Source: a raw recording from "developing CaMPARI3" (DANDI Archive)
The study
CaMPARI is a fluorescent calcium sensor that violet light converts permanently from green to red while calcium is high. It also dims reversibly on binding calcium. The authors expressed CaMPARI1 and candidate variants in mice with viral vectors and compared them by two-photon imaging of visual cortex.

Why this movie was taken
It is one of many recordings made to compare sensors. A living mouse (AAV V15 D5, P60) expresses variant 15 (CaMPARI3) from a locally injected AAV; 950 nm excitation, 200 µm deep by the recording's name, during visual stimulation of unstored type and timing. Left: fluorescence, darker when calcium rises. Right: same area, fall below each pixel's 85th percentile in noise units, whiter for more dimming. The clip runs 0 to 59.6 s, 150 frames about 0.4 s apart, each averaging 12 raw frames; smoothed in time and space, so brief events are blurred. It is a 124 x 124 px crop of a 512 x 512 field, enlarged 3-fold; crop and excerpt were placed using the authors' traces, not at random. Scale unknown; motion and bleaching uncorrected; faint flickering mottle is noise. Movement, bleaching, stray light or vessel shadows can also show.

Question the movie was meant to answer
Does the sensor's fluorescence change during the recording, and if so where, when and for how long?

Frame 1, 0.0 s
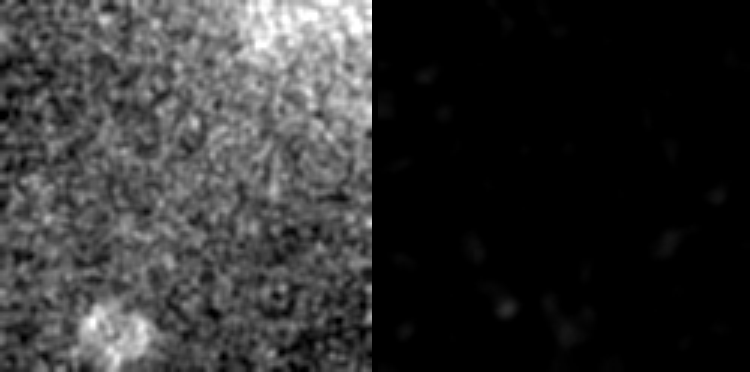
The tissue is visual cortex of a living mouse, about 200 µm down by the recording's name and so probably layer 2/3, where neurons made to express CaMPARI3 by a virus sit in a felt of dendrites and axons. When such a neuron fires, voltage-gated channels admit calcium, and pumps and exchangers then clear it over roughly a second. CaMPARI3 binds that calcium and dims, then recovers as calcium falls, so activity should appear here as a transient loss of fluorescence. The experiment asks whether this dimming can be detected in vivo during visual stimulation; permanent conversion would need violet light, which the background does not mention for this clip.

One rounded, bright body near the lower left is probably a sensor-filled soma, its mottled, slightly darker interior perhaps a nucleus with less sensor. The broad glow at the upper right could be dense labelled neuropil or another strongly expressing cell, and the dim grainy remainder is probably neuropil with weaker signal.

At the start the tissue appears close to its bright, low-calcium state: the dimming map is almost empty. A faint spot at the soma's upper edge is as weak as patches elsewhere, so I would not call it activity yet.

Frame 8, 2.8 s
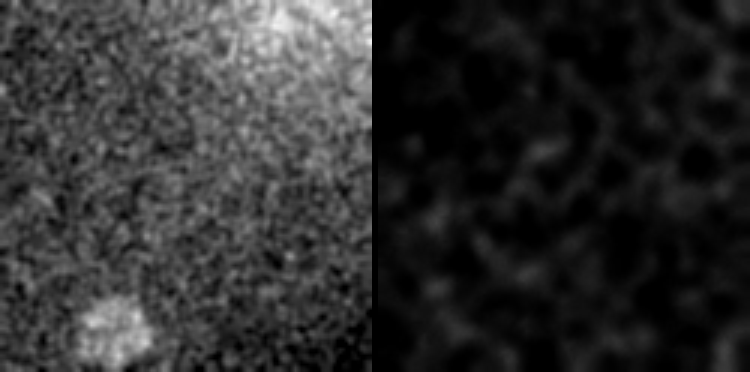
Fluorescence has begun to fall across the tissue, as would happen if calcium were rising in many axons and dendrites at once. The neuropil holds steady until about 2.0 s, then loses about 5% of its recorded intensity by 2.8 s, and the glow at the upper right loses about 7%. Visual input could do this: incoming axons and the dendrites they excite admit calcium together, and CaMPARI3 in their mixed, unresolved processes dims as a diffuse field.

Brighter tissue loses more: the glow falls by nearly twice as many units as the neuropil. Losing an added background, such as light from the stimulus display, should take away about the same amount everywhere, so it explains this poorly. A small focus shift remains possible, and so does blood. In mice expressing GFP, which does not sense calcium, gratings also darkened visual cortex, mainly because widening vessels absorbed more light (PMC12119086).

The soma dims in step with the tissue, by about 5%, and does not stand out in the map, so nothing shows that this neuron fired. Its earlier spot faded within a second, consistent with noise, and its interior mottle changes from frame to frame, so single frames cannot settle whether it shows a nucleus.

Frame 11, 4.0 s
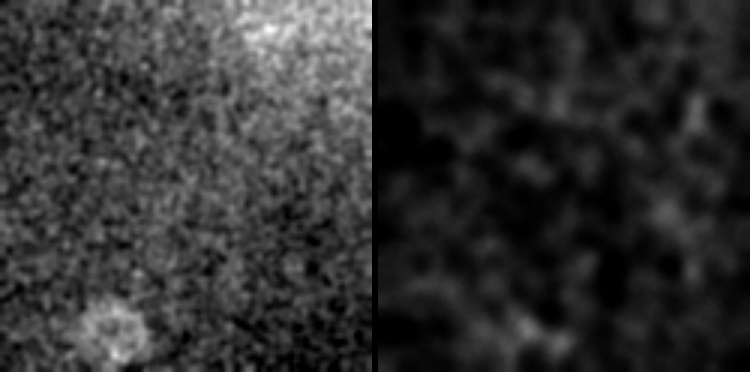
The shared loss of fluorescence reaches a floor and holds there, so if it is calcium, the axons and dendrites are still being driven. The neuropil stops dimming at about 3.6 s, some 6 to 7% below its starting level, and has not begun to recover by 4.0 s, about two seconds after the fall began. A single brief calcium transient would probably be fading by then, so sustained or repeated visual input fits better. A fall completed in little over a second and then held does not look like slow focus drift, but widened vessels could hold the light down in the same way.

The soma now looks dimmer, and by 4.0 s resembles a ring around a darker centre. A nucleus with less sensor would look this way, which partly revives that reading, though one smoothed frame is weak support. The strongest dimming in the map lies along the soma's side and in the adjacent neuropil rather than filling the cell. Calcium entering the cell's rim or a neighbouring process could cause this, but so could a slight movement of the bright edge, so I would not yet say this neuron fired.

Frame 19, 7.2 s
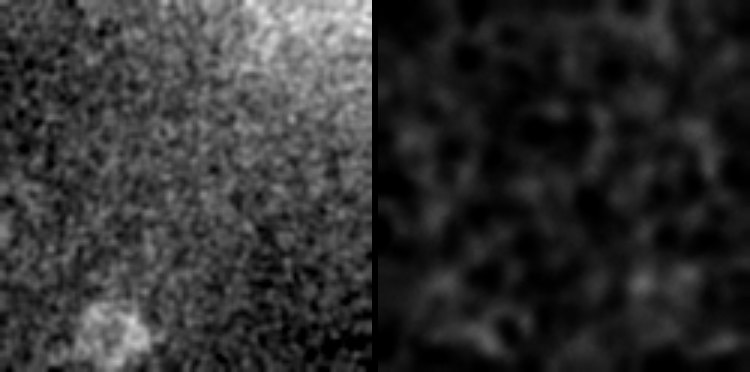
The axons and dendrites hold their shared dimming for several seconds, as continued visual drive would produce if this is calcium. From 3.6 to 7.2 s the neuropil stays almost flat, 6 to 7% below its level before the fall, while its patches mostly rearrange like noise. Such a plateau could mark a stimulus that stays on, or vessels that stay widened.

The labelled neuron adds little of its own. From 4.4 to 6.0 s the dimming moves from beside the soma onto part of it, and the cell reaches its dimmest near 4.8 s, about 10% below its start. However, a cell this bright should lose nearly that much simply by sharing the field's loss, because brighter tissue everywhere dims by more. By 7.2 s the soma has regained some brightness while the neuropil has not, with faint dimming left at its lower edge. A few spikes followed by calcium removal could give that small extra change, but so could slight movement, and swings of this size are close to the noise.

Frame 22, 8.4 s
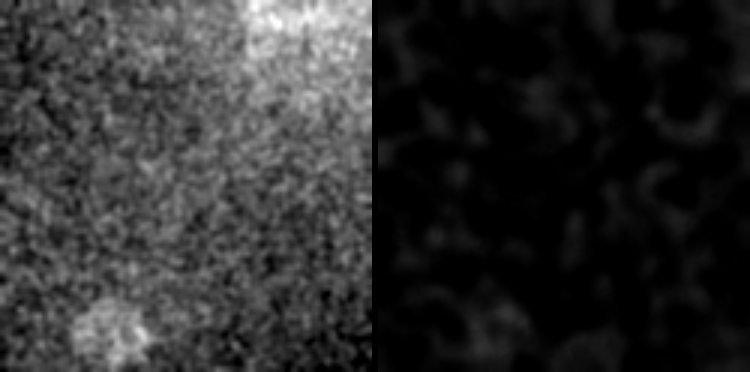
The neuropil begins to regain its fluorescence, as it would if calcium were being cleared from many dendrites and axons together and CaMPARI3 were releasing it. The change starts at about 7.6 s, and by 8.4 s the neuropil and the upper-right glow have recovered roughly half of what they lost. The dimming map looks nearly empty sooner because it hides the weakest dimming. Bleaching is not reversed this way. A dim spell of nearly six seconds, entered within about a second and left a little more slowly, could reflect visual drive switching on and off. Blood vessels widening and narrowing with that drive, or a shared focus change, would fit as well without stimulus timing.

The soma does not clearly follow. It brightens by less than 1% from 7.2 to 8.4 s while the neuropil gains about 3%, and a faint dimming stays on part of it. Residual calcium in this neuron could explain the delay, though the difference is small enough for slight movement or noise to produce it.

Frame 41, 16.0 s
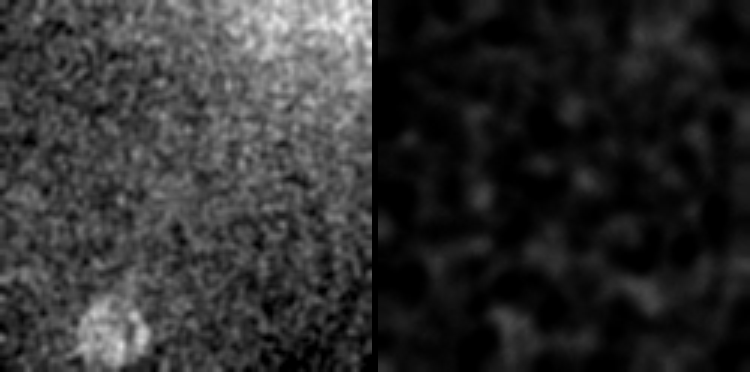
The neuropil goes through a bright, low-calcium phase and then begins to dim again, as it would if many axons and dendrites were being driven a second time. It finishes brightening by about 10 s and stays near that level to 14.0 s. Faint patches spread across the map by 14.8 s and are stronger at 16.0 s, while the neuropil and the upper-right glow darken together. This onset follows the first by about 12 s, but the neuropil falls only about half as far and takes nearly two seconds to do it. Repeated visual stimulation could do this, with a weaker response this time, and the return makes a one-off drift less likely. Vessels widening with each stimulus, or rhythmic movement, could repeat too.

The soma recovers more slowly than the neuropil: weak dimming lingers on one side until about 11.6 s, and the cell reaches its full brightness near 13.6 s. It then dims by about 5% from 14.0 to 16.0 s, no more than its brightness would predict from the shared loss. The loss is almost all on one side of the cell, as at 4.0 s, so calcium in a neighbouring process or a slight shift of the edge explains it better than firing of the whole cell.

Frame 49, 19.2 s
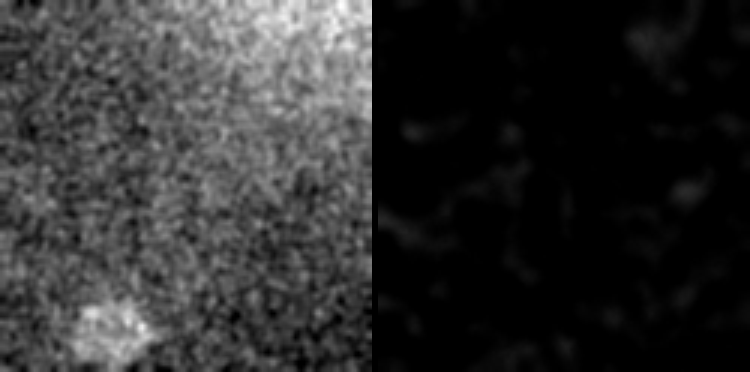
The neuropil regains its fluorescence again, as it would if calcium were being cleared from its axons and dendrites. Dimming is strongest around 16.0 to 16.4 s, thins gradually from 17.2 s and has nearly gone by 19.2 s, while the tissue brightens broadly. This second spell lasted roughly four seconds, shorter than the first, and faded more slowly than it did at 8 s. Two unequal spells are compatible with variable visual responses, but they give no firm stimulus rhythm.

The soma shows no dimming of its whole body. The patch along its side disappears by 17.2 s, and by 18.0 to 19.2 s the cell looks wider, reaching into the place where that patch lay. A small movement or focus change would explain both, so it now seems more likely than calcium there, and it could contribute to the shared dimming.

A weak patch within the upper-right glow outlasts the rest, from 17.2 to 19.2 s. Lingering calcium in a local process is possible, but so is a shifted brightness gradient.

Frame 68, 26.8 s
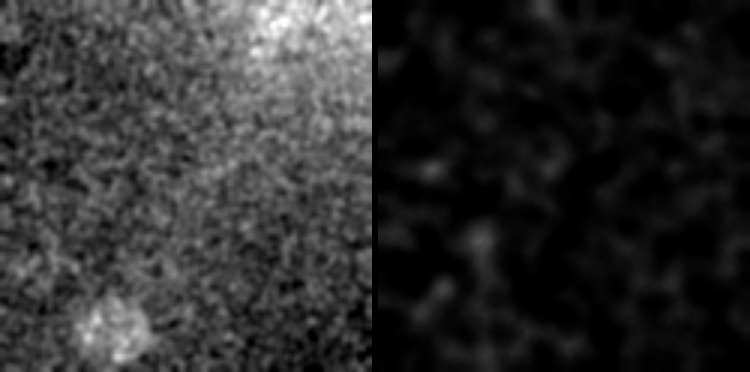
The axons and dendrites appear to enter a third shared dimming after a long low-calcium phase, consistent with a new round of visual drive. From 19.2 to 25.6 s the dimming map holds only scattered faint spots. By 26.8 s weak patches cover much of it and the neuropil has darkened broadly, so the change began within about a second.

The three onsets now lie roughly 12 s apart, so I was too cautious in finding no rhythm: onset timing looks fairly regular even though the first two spells differed in length. A repeating stimulus would explain this, with calcium entering many processes together each time. Light from a cycling display would share that timing, and movement evoked by the stimulus could too.

The soma keeps a recognisable ring through 25.6 s, then looks duller and less ring-like at 26.8 s. The stronger patches lie in neuropil above and beside it rather than filling it, so this neuron still shows no clear firing.

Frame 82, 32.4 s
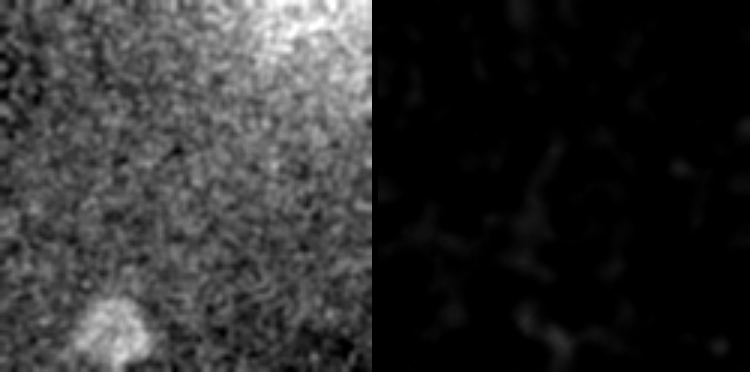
The axons and dendrites complete a third round of dimming, and CaMPARI3 regains its fluorescence as it would if calcium were being cleared from them together. Patches cover most of the map from 27.6 to 30.4 s, then largely vanish by 31.6 s while the neuropil and upper-right glow brighten. This spell lasted about five seconds, close to the earlier ones, and its end was fast, so repeated visual drive remains plausible, as do vessel changes that follow it.

The soma takes part more than I allowed at 26.8 s. It loses about 7% of its intensity, some 9 units more than the shared loss predicts for tissue this bright, and returns bright and rounded at 32.4 s. This is the first spell in which the cell seems to add dimming of its own, so a few spikes are possible. The extra loss is only about twice the variation found in comparable areas of neuropil, though, and it lies mainly along one side of the cell. A small, repeated displacement of that bright edge could give the same result, so firing is suggested rather than shown.

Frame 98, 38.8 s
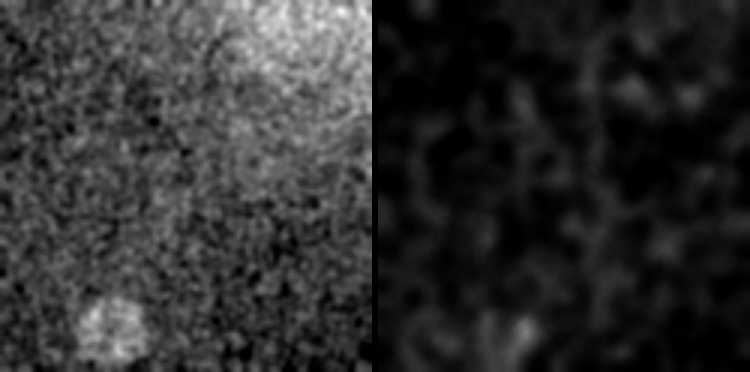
The axons and dendrites enter a fourth shared dimming, as if visual drive were again admitting calcium into many of them at once. The neuropil stays bright and the dimming map nearly empty through 37.6 s, then patches spread over the field and the upper-right glow darkens by 38.8 s. This onset is again about 12 s after the last, and another recording from this mouse dims at the same point of a 12 s cycle counted from its own start. Random drift, spontaneous activity and free-running vessel rhythms would not keep that time, so something locked to the stimulus sequence is likely. Evoked calcium would keep it, but so would evoked movement or the vessel widening that follows evoked activity. Display light is less likely, because brighter tissue loses more.

The soma's strongest dimming returns to the same side, now with its lower part, where a short extension visible earlier has faded. Calcium in the cell's rim and a process there could do this, but so could a small repeated shift, since the cell also looks narrower.

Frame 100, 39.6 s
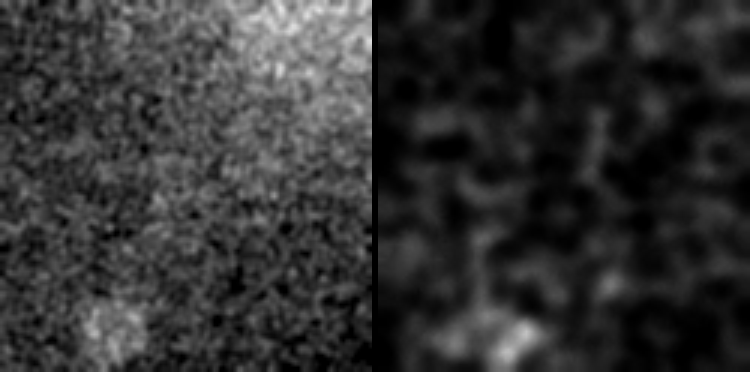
The labelled neuron now gives its clearest sign yet of a calcium rise. Dimming beside the soma at 38.8 s strengthens and spreads across much of the cell by 39.6 s, while the soma loses brightness and its rim blends into the centre. Spikes opening calcium channels around the cell body could do this, with CaMPARI3 in the cytoplasmic rim dimming most, and a rise over about 0.8 s suits calcium building up through several spikes.

The shared dimming deepens at the same time: by 39.6 s the neuropil is about 5% below its bright level, the upper-right glow about 8% and the soma about 12%. The glow is at least as bright as the soma, so a loss of light common to the whole field would have dimmed them about equally. The soma's extra loss therefore probably belongs to this cell. A focus shift would dull a compact cell more than diffuse neuropil, and the uneven dimming, still strongest at the familiar edge, keeps that possible.

A faint dimming strand reaches up from the soma from 39.2 s. It could be a dendrite sharing the calcium rise, but no matching process is visible in the fluorescence and similar strands occur elsewhere.

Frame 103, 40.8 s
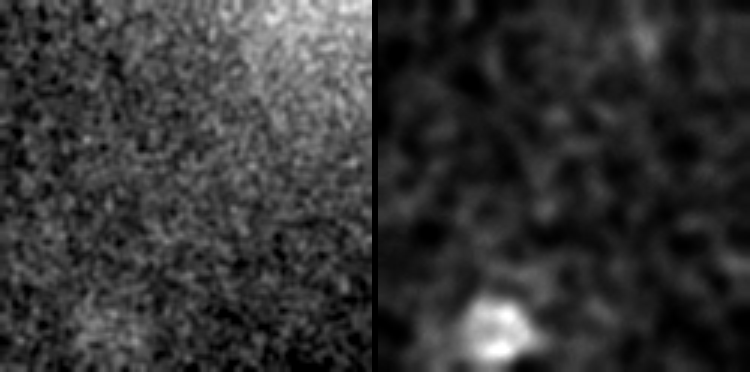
The labelled neuron is now very probably firing, with calcium high throughout its cell body. From 40.0 to 40.8 s the dimming stops being one-sided and fills the soma's rounded outline, while the cell fades almost into the surrounding neuropil. By 40.8 s the map shows a faintly weaker centre inside a stronger rim, as expected if CaMPARI3 sits mainly in the cytoplasm around a nucleus. A build-up over nearly two seconds suits repeated spikes adding calcium faster than pumps remove it.

The soma has lost about 18% of its recorded intensity, against about 6% in the neuropil and 9% in the upper-right glow, which is brighter than the cell. Shared loss of light, whether from the display or from blood above the tissue, would account for less than half of the soma's fall. No bright edge appears beside the cell and its outline does not widen, which argues against sideways movement or simple blurring. A shift in depth remains possible, and recovery should test it.

The strand above the soma fades by 40.4 to 40.8 s while the soma's dimming grows, which weakens my suggestion of a dendrite sharing the rise.

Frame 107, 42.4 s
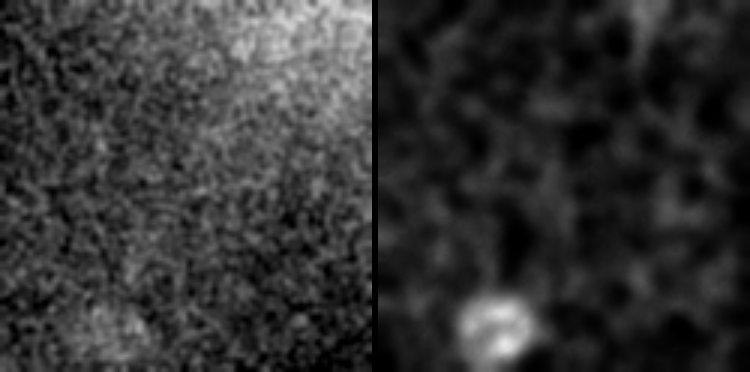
The labelled neuron keeps calcium high for about another second and then begins to clear it. The soma is dimmest at 41.2 to 41.6 s, nearly 19% below its bright level. Dimming fills its outline to 42.0 s, but the centre weakens first, leaving a ring. By 42.4 s the ring is fainter too, and the cell is slightly brighter against the neuropil. CaMPARI3 in cytoplasm around a sensor-poor nucleus would give this ring, so it strengthens the nucleus reading. The fall is slower than one brief transient, probably because some spikes continue while pumps remove calcium, or because the sensor releases it slowly.

The neuropil and the upper-right glow are still almost fully dimmed: both reach their lowest level at 42.0 s and have only started back at 42.4 s. The soma turns a few tenths of a second before them, so its recovery is not simply the field brightening again. That separate timing makes shared light loss still less likely as the cause of its extra dimming, though a bright rim moving out of focus could also produce a ring.

A narrow patch in the upper-right glow strengthens from 41.6 s, perhaps a local process. It lies where another lingered at 17 to 19 s, on a bright edge where a small shift would also show.

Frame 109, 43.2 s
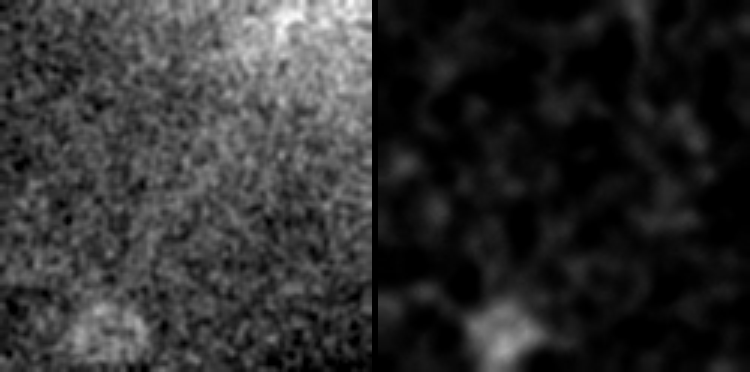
The labelled neuron is now clearly recovering, as expected if firing has slowed or stopped and pumps and exchangers are removing calcium faster than it enters. The soma's dimming weakens steadily from 42.4 to 43.2 s, to about two-thirds of its peak strength in the map, while the cell regains its rounded outline and a brighter rim in the same place. That return rules out bleaching as the cause. A depth shift that has reversed could still look like this, but it would have to affect the soma far more than its surroundings.

The neuropil and upper-right glow are brightening too and have regained nearly half of their loss. The soma is at a similar fraction of its own, larger recovery, so the cell stands out because it dimmed further, and no clear lag is visible yet. Cell body and surrounding processes may be clearing calcium together as the drive ends, or the field may be brightening as vessels narrow while the cell separately clears its own load.

A faint oblique band shows in the fluorescence above the soma. It is present weakly throughout the recording so far, so it is probably a real labelled process, perhaps a dendrite, rather than noise. It lies beside the map's weak strand, so it does not revive the idea of a dendrite sharing the rise.

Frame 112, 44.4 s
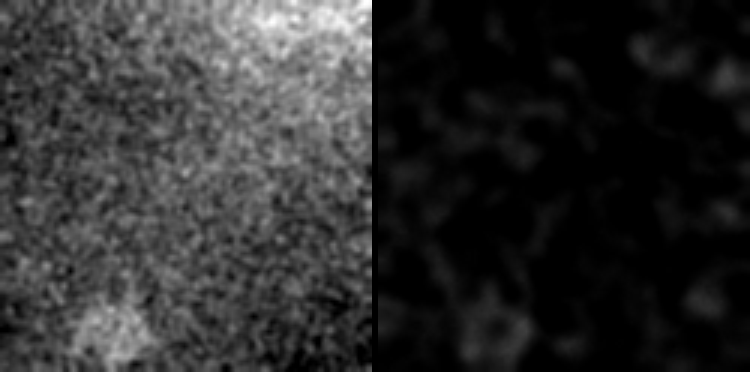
The labelled neuron is clearing its calcium smoothly but has not finished. The soma's dimming falls from 43.2 s to a faint ring by 44.4 s, when the cell has regained about two-thirds of its lost intensity in the same place. This fall, spread over about two seconds since 42.4 s, fits pumps and exchangers removing calcium with little new firing, possibly slowed by the sensor's own release. The episode has so far lasted nearly six seconds and is reversing, so a burst of spikes during the fourth spell remains the best reading.

The remaining ring in the dimming map suits a little calcium still held in cytoplasm around the nucleus. The brightness of the soma's centre varies from frame to frame about as much as noise would make it, so its filling in at 44.0 to 44.4 s is no evidence of a focus change.

The neuropil has regained about three-quarters of its loss, slightly more than the soma. A short stub atop the soma is too weak to call a dendrite.

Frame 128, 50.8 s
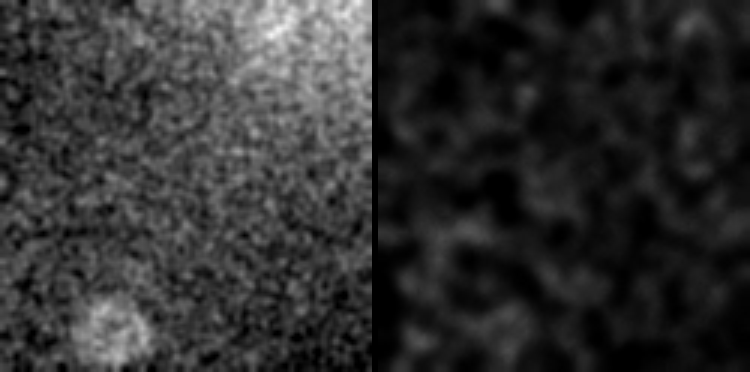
The axons and dendrites enter a fifth shared dimming after several seconds of low calcium, consistent with visual input again driving many processes together. The dimming map is nearly empty at 47.6 to 48.8 s, holds faint patches at 49.6 s, then fills by 50.8 s as the neuropil and upper-right glow darken. This is again about 12 s after the last onset, so the tissue keeps the cycle's time, though evoked vessel changes and movement would keep it too.

The labelled neuron does not quite regain its earlier brightness first. From about 46 to 49.6 s it holds steady about 4% below its level before the fourth spell, with a faint ring and then an arc left in the map, while the neuropil is almost clear. A little calcium left in the cytoplasm, or sensor slow to release it, would leave such a remainder, but either should keep fading. A plateau instead suits weak continued activity, or a slow change in how the cell sits in focus. By 50.8 s the soma is still bright and its patch scarcely exceeds those around it, so the new cycle has not yet visibly made this neuron fire.

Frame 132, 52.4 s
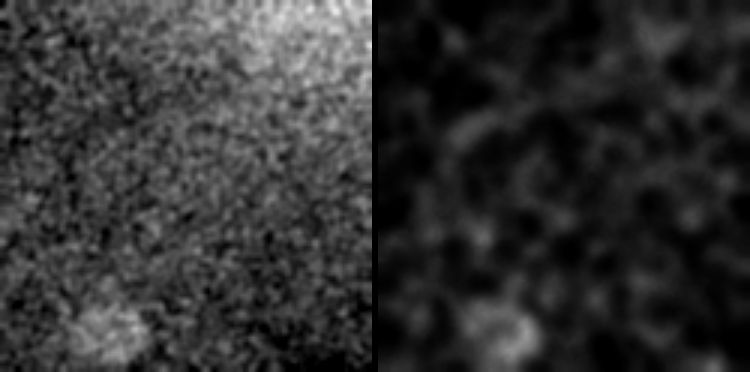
The labelled neuron may join the fifth cycle with a second, much weaker calcium rise. Its dimming strengthens after 51.2 s, covers much of the cell body by 51.6 to 52.0 s, and forms an uneven ring by 52.4 s, while the soma dulls but stays visible. Fewer spikes than at 40 s would admit less calcium and dim CaMPARI3 less, and the ring again suits sensor in cytoplasm around a nucleus. The cell's extra dimming begins one to two seconds after the neuropil's onset, perhaps because calcium must build up over several spikes before it stands out.

The neuropil has reached its floor by 51.2 s and stays there while the soma loses nearly 3% more, so shared light loss does not explain that step. The total beyond the shared loss is only about 5%, however, roughly what the cell showed in the third spell and about twice the variation of comparable neuropil. The strongest dimming moves from one side of the cell to the other, which fits a fixed bright edge poorly, but a focus shift locked to the stimulus remains possible.

A curved strand in the neuropil persists from 51.6 s; it could be a process, but the fluorescence shows no matching structure.

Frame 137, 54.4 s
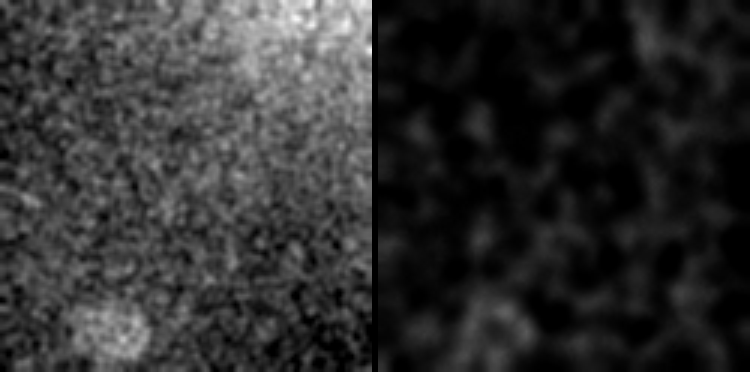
The neuropil starts to recover from its fifth dimming, while the labelled neuron's own small dimming has not clearly begun to clear. A ring of dimming is distinct at 52.8 to 53.2 s and fainter by 54.4 s, and the soma brightens slightly in the same place. That brightening is no more than the whole field shows. Measured against the recovering neuropil, the cell is still about 5% too dim at 54.4 s, after a brief partial return at 53.2 s. If this is calcium, occasional spikes are probably keeping it raised, or the sensor is slow to release it. The darker middle of the ring again fits a sensor-poor nucleus, though a small focus change locked to the cycle could also leave a rim.

The neuropil brightens gradually from about 53.2 s, but by 54.4 s it has regained only about a third of its loss. The map makes it look further along, because the weakest dimming is hidden.

Dimming briefly extends from the soma's top at 52.8 to 53.2 s, perhaps into a dendrite base, though no process is resolved there. The curved neuropil strand is gone by 53.2 s, so it was probably noise. A narrow patch in the upper-right glow persists, as in earlier spells, making a local process or recurrent brightness shift likelier than chance.

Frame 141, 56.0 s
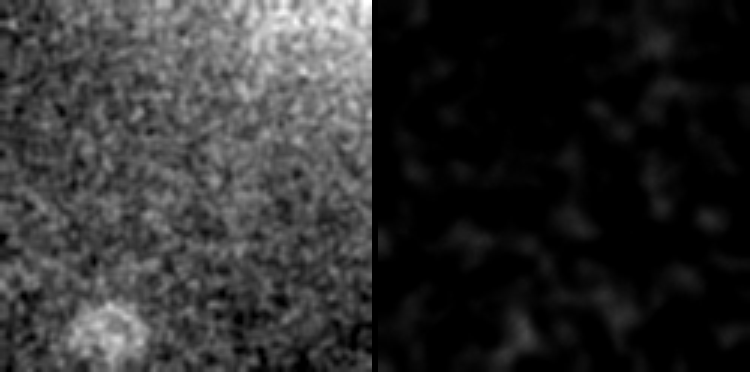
The labelled neuron loses its small extra dimming, and the axons and dendrites return most of the way to their low-calcium state. The soma's ring of dimming holds through 54.8 to 55.2 s, shrinks to an arc at 55.6 s and is gone by 56.0 s, while the cell brightens by about 5%. Pumps and exchangers removing a modest calcium load would do this within about a second. A focus shift returning to its starting depth could do it too. The cell also shows a brighter rim around a darker centre at 56.0 s, as sensor-filled cytoplasm around a nucleus would, but a single frame of this is within the noise.

The neuropil brightens over the same second or so, and both pass the midpoint of their recovery within about 0.2 s of each other, so the soma hardly lags. Calcium ending in the cell and in its surroundings together would explain that, but so would a change shared by the whole field.

A weak patch at 56.0 s sits on the soma's familiar edge, where a slight movement is as likely as residual calcium. The narrow patch in the upper-right glow fades late again.

